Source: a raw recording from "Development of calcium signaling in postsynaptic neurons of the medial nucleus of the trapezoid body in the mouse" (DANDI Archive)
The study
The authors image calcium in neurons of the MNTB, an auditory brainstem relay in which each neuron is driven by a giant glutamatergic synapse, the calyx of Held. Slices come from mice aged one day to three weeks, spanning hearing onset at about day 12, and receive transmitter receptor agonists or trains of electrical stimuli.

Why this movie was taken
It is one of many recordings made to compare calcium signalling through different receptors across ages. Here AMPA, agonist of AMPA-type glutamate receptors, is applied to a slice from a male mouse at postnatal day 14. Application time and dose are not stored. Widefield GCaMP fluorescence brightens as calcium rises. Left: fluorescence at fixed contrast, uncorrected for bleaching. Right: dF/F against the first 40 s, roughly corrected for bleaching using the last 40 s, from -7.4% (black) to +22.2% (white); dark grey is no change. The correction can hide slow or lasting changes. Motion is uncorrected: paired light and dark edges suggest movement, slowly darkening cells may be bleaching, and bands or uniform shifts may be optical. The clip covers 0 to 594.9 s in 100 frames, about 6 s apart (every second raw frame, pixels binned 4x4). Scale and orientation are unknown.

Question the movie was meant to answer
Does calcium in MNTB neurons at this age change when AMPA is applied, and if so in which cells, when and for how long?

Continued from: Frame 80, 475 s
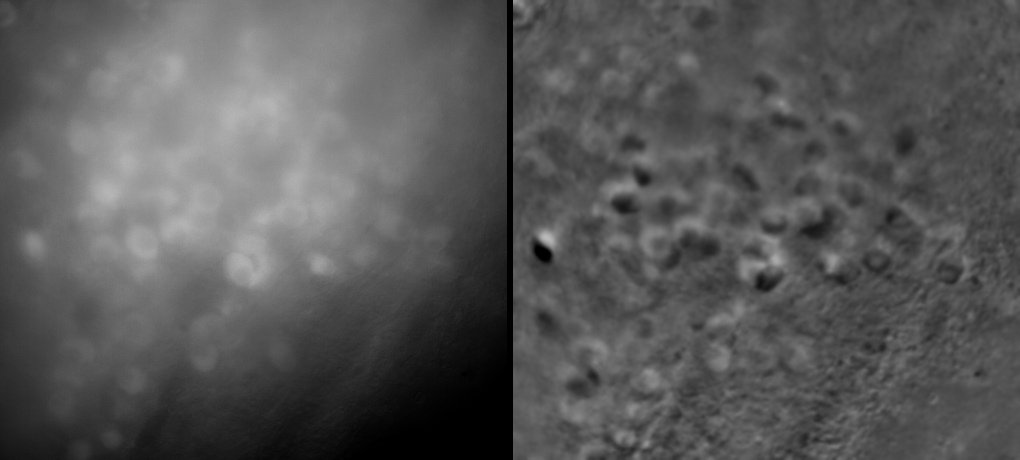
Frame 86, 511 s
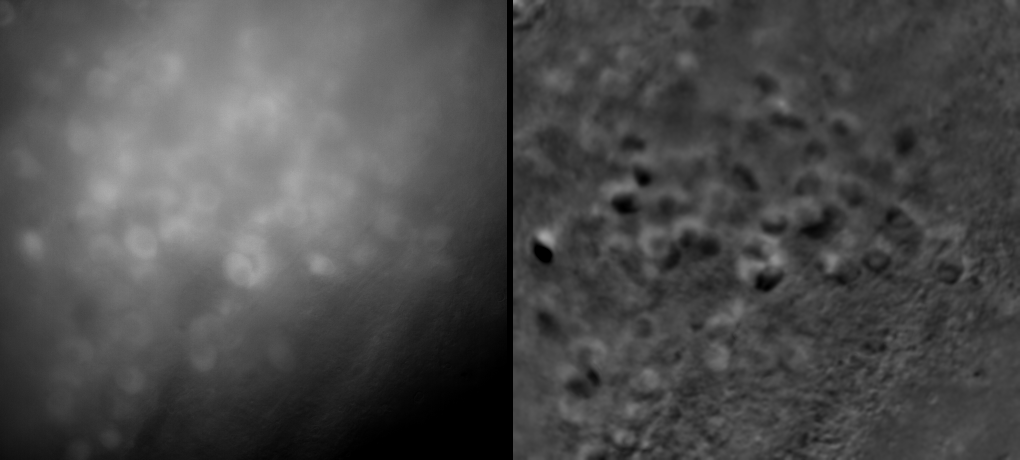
The MNTB neurons show no new calcium rise, and no soma changes clearly on its own over these 36 s. The dimming from about 499 s, strongest at 511 s, spans somata, neuropil and the cell-poor margin together, so it is more likely a change in illumination or readout than calcium leaving the cells.

Against that dimmer background, the compact scattered cell and its faint neighbours keep nearly the same contrast. Their slow fading has therefore paused or is too gradual to detect here, and what remains could be a small residual calcium load or a lasting focus difference. The dark main-group somata also keep their pattern, as expected from accumulated bleaching and displacement rather than ongoing calcium extrusion.

Nearly 6 min after the response began, the neurons have probably settled close to resting calcium. The absence of a second rise gives no sign of renewed AMPA drive or delayed calcium overload, although a small, slow change could be hidden by the bleaching correction.

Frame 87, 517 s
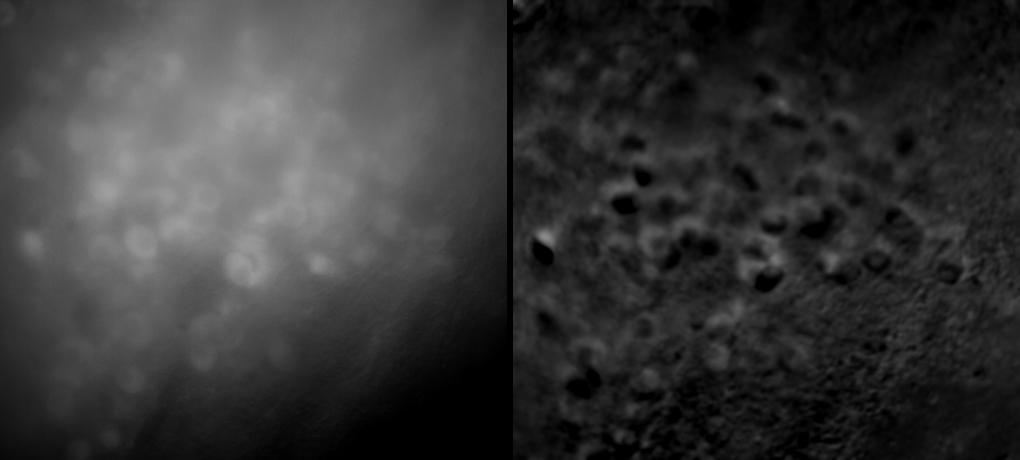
The MNTB neurons show no calcium change of their own over these 6 s, although the whole slice dims abruptly, more than in the earlier dips. Somata, neuropil and the cell-poor margins all darken together, with the margins at least as dark as the cell-rich middle. Calcium removal should be strongest in the GCaMP-filled somata and make them fade into their surroundings. Instead, the compact scattered cell, its ring-like neighbour and the upper stacked neuron keep roughly the same contrast, and the cells hold their positions and outlines. A drop in lamp output or camera readout is therefore much more likely than a synchronous fall in calcium.

The neurons probably remain close to resting calcium, with any small residual load in the scattered cells unchanged. The already dark main-group somata now reach the bottom of the dF/F range, so their deeper black cannot be read as further clearance.

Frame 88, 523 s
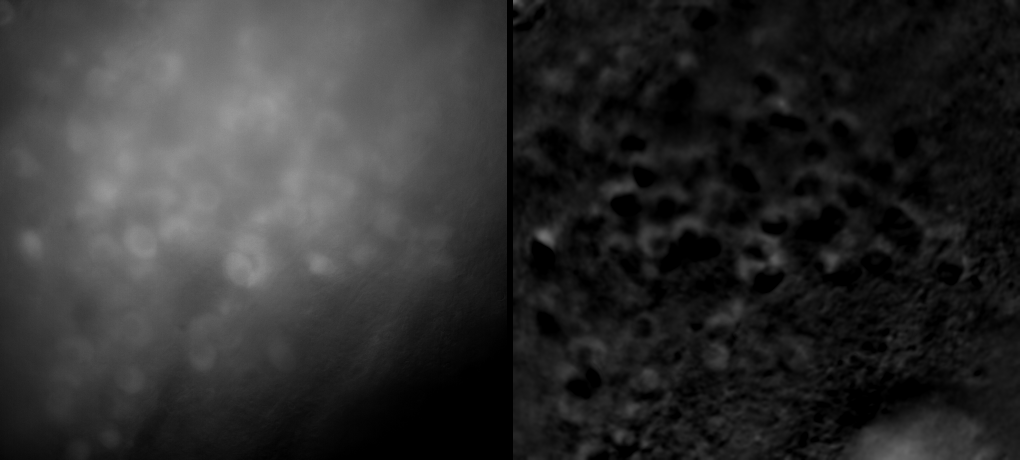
The MNTB neurons show no identifiable calcium change over these 6 s. The middle of the slice dims further, and more somata in the main group merge into solid dark shapes, but the neuropil between them darkens just as much while the already dim margins hold or lighten slightly. Many of these cells were already near the bottom of the dF/F range, so the merging is clipping rather than a newly shared fall in calcium. The compact scattered cell, its ring-like neighbour and the soma beside the stacked pair remain lighter than the tissue around them, so any small residual load there is probably unchanged.

A broad, smooth patch brightens suddenly in the dimmest, cell-poor margin. It is much larger than a soma and contains no resolved cells, and a little stray light there would give a large dF/F, so a calcium wave in neurons or glia is unlikely. With the general dimming, it points to a disturbance of the light path, perhaps at the bath surface, rather than the simple lamp or camera drop I favoured at 517 s.

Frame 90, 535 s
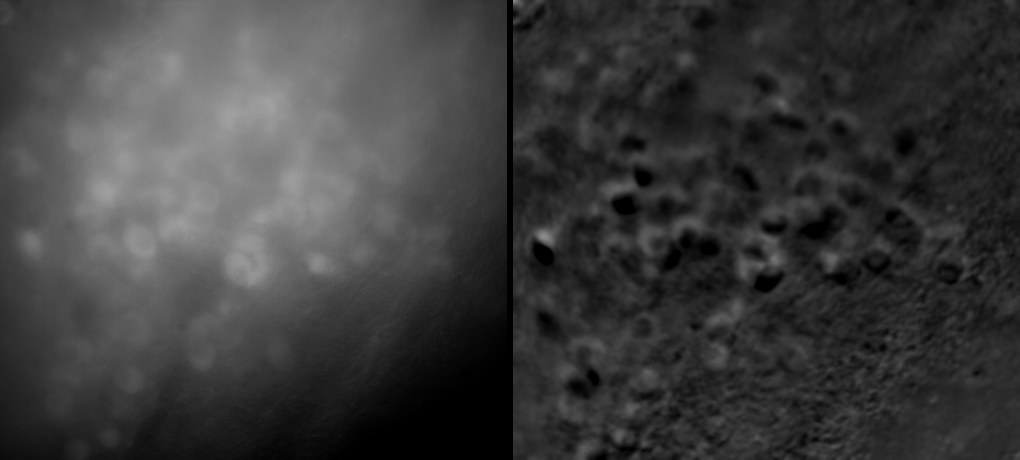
The MNTB neurons show no new calcium rise over these 12 s. The whole slice lightens again, mostly between 529 and 535 s, with somata, neuropil and cell-poor margins recovering together. AMPA-driven entry should lift the somata above their surroundings. Here the compact scattered cell, its ring-like neighbour and the upper stacked neuron keep about the same contrast, so the earlier dimming was optical and any residual calcium load in them is probably unchanged.

Main-group somata that had merged into solid dark shapes separate again, some with lighter interiors, which confirms that clipping had hidden them. Several, including part of the lower stacked neuron, remain well below baseline, as bleaching and displacement would leave them.

The bright patch in the cell-poor margin has largely gone by 529 s without spreading into cells, further weakening a calcium wave. It fades before the general dimming lifts, so the single cause I suggested at 523 s is less certain.

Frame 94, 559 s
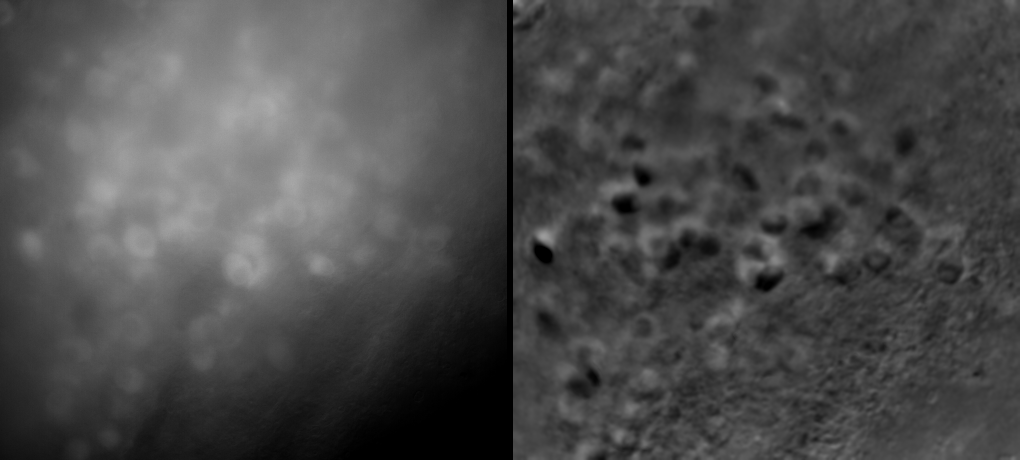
The MNTB neurons show no new calcium rise over these 24 s. After a brief further dip at 541 s, confined mainly to the slice margins, the whole slice lightens through 559 s, but neuropil and the cell-poor margins lighten at least as much as the somata. The compact scattered cell and its ring-like neighbour keep the same contrast with their surroundings, whereas AMPA-driven entry should make them stand out more. The lightening is therefore probably optical, and any residual calcium load in these cells is unchanged as far as can be seen.

Main-group somata, including part of the lower stacked neuron, remain darker than nearby tissue, as bleaching and displacement would leave them. The light-dark edges on the isolated cell also persist, so its calcium is still unreadable.

About 6.5 min after the response began, the neurons give no sign of renewed drive. Because the bleaching correction relies on these last 40 s, the slice's return toward baseline grey cannot by itself show that calcium is back at rest.

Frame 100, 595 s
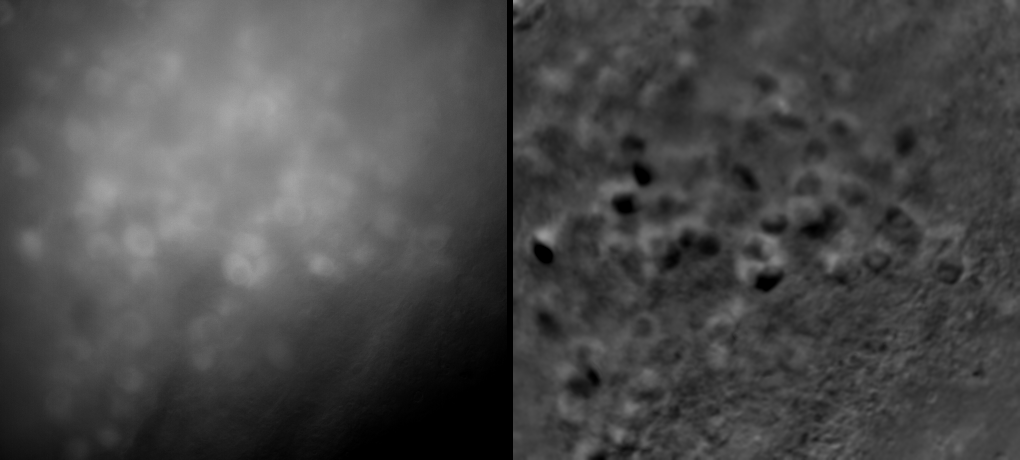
The MNTB neurons end the recording without a second calcium rise, about 7 min after the AMPA response began. The compact scattered cell, its ring-like neighbour and the upper stacked neuron keep nearly the same contrast with nearby tissue. The dip at 565 s darkens mainly the slice margins and reverses by 571 s, so it is optical. A bright soma at the border on the far side looks slightly less dark, but without whole-cell brightening this is more likely displacement than calcium entry.

Overall, many but not all visible neurons showed a nearly synchronous rise that appeared at 168 s, grew to a peak of typically 14% near 192 s and declined slowly and unevenly, falling to half by about 250 s in most cells. AMPA probably caused it by opening its receptors and depolarizing the cells. In three other slices given AMPA in this study, brightening also begins between about 145 and 170 s, which supports a common application time, but without the stored time or a receptor blocker the link is still inferred. Bleaching, its correction and movement leave the end of recovery uncertain, and the isolated cell's response unknown.

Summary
MNTB principal neurons normally receive glutamate from calyces of Held; here, AMPA should activate their receptors directly. Calcium could then enter through calcium-permeable AMPA receptors or voltage-gated channels, while pumps, exchangers and organelles remove it.

From 0 to 162 s the neurons showed no convincing calcium response, although the slice drifted and changed focus. By 168 s many somata brightened as whole cells, in both the main group and the scattered cells beyond it. More joined by 174 s, and the signal kept climbing, more slowly from 180 s, to a peak near 192 s of typically 14%, and about 20% in the brightest cells. The tissue between somata rose too. From about 198-204 s many cells faded, but the lower neuron of a stacked pair and a bright neuron near the isolated cell stayed near 20% to about 216 s. Most cells had lost half their gain by about 250 s, and by 318 s much of the main group had lost most of it, while a few scattered cells faded over minutes. No second rise appeared by 595 s. Late darkening probably reflects bleaching, displacement and focus change; broad dips, such as those around 511-523 s, were optical.

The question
The movie answers this partly. Calcium very probably rises in many, but not all, visible neurons at P14. Frames 162-174 s show the onset most clearly, because cells brighten abruptly without moving; 180-192 s show the continued rise to the peak. Decline is visible from about 204 s and advanced in much of the main group by 318 s. The response falls to half about 80 s after onset in most cells that can be followed (roughly 65-120 s), with a tail of 2-3 min or longer. Its exact end is uncertain because bleaching, its correction and focus change alter the baseline. The isolated bright cell is unreadable. AMPA as the cause is inferred, since no application time or blocker is recorded, but three other slices given AMPA also begin to brighten between about 145 and 170 s, which supports it.

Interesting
1. The brightening has a spatial order: the cell-poor side and the cells beside it rise and peak first, and the side toward the isolated cell reaches half its rise about 10 s later and peaks up to 20 s later. AMPA washing across the slice could produce this. Confidence is low to moderate, because the order lies mostly in the diffuse signal and soma contrast alone shows none at onset. Faster imaging with a dye in the AMPA solution would test it.

2. The lower stacked neuron held its signal while its neighbours recovered. It may clear calcium poorly, perhaps through mitochondrial overload or injury. Confidence is low, since its signal saturates the display and movement and focus change affect it. Motion-corrected volumetric imaging with a mitochondrial calcium sensor and a viability dye would help.

3. Several somata look ring-like in late raw frames, and one beside the lower stacked neuron sharpens between 318 and 397 s to show a darker round interior. GCaMP excluded from nuclei probably becomes visible as focus changes; swelling or redistribution of the indicator is also possible. Confidence in the ring shape is moderate to high, in its cause moderate. Z-stacks with a nuclear dye and a calcium-insensitive volume marker, with and without AMPA, would separate these.

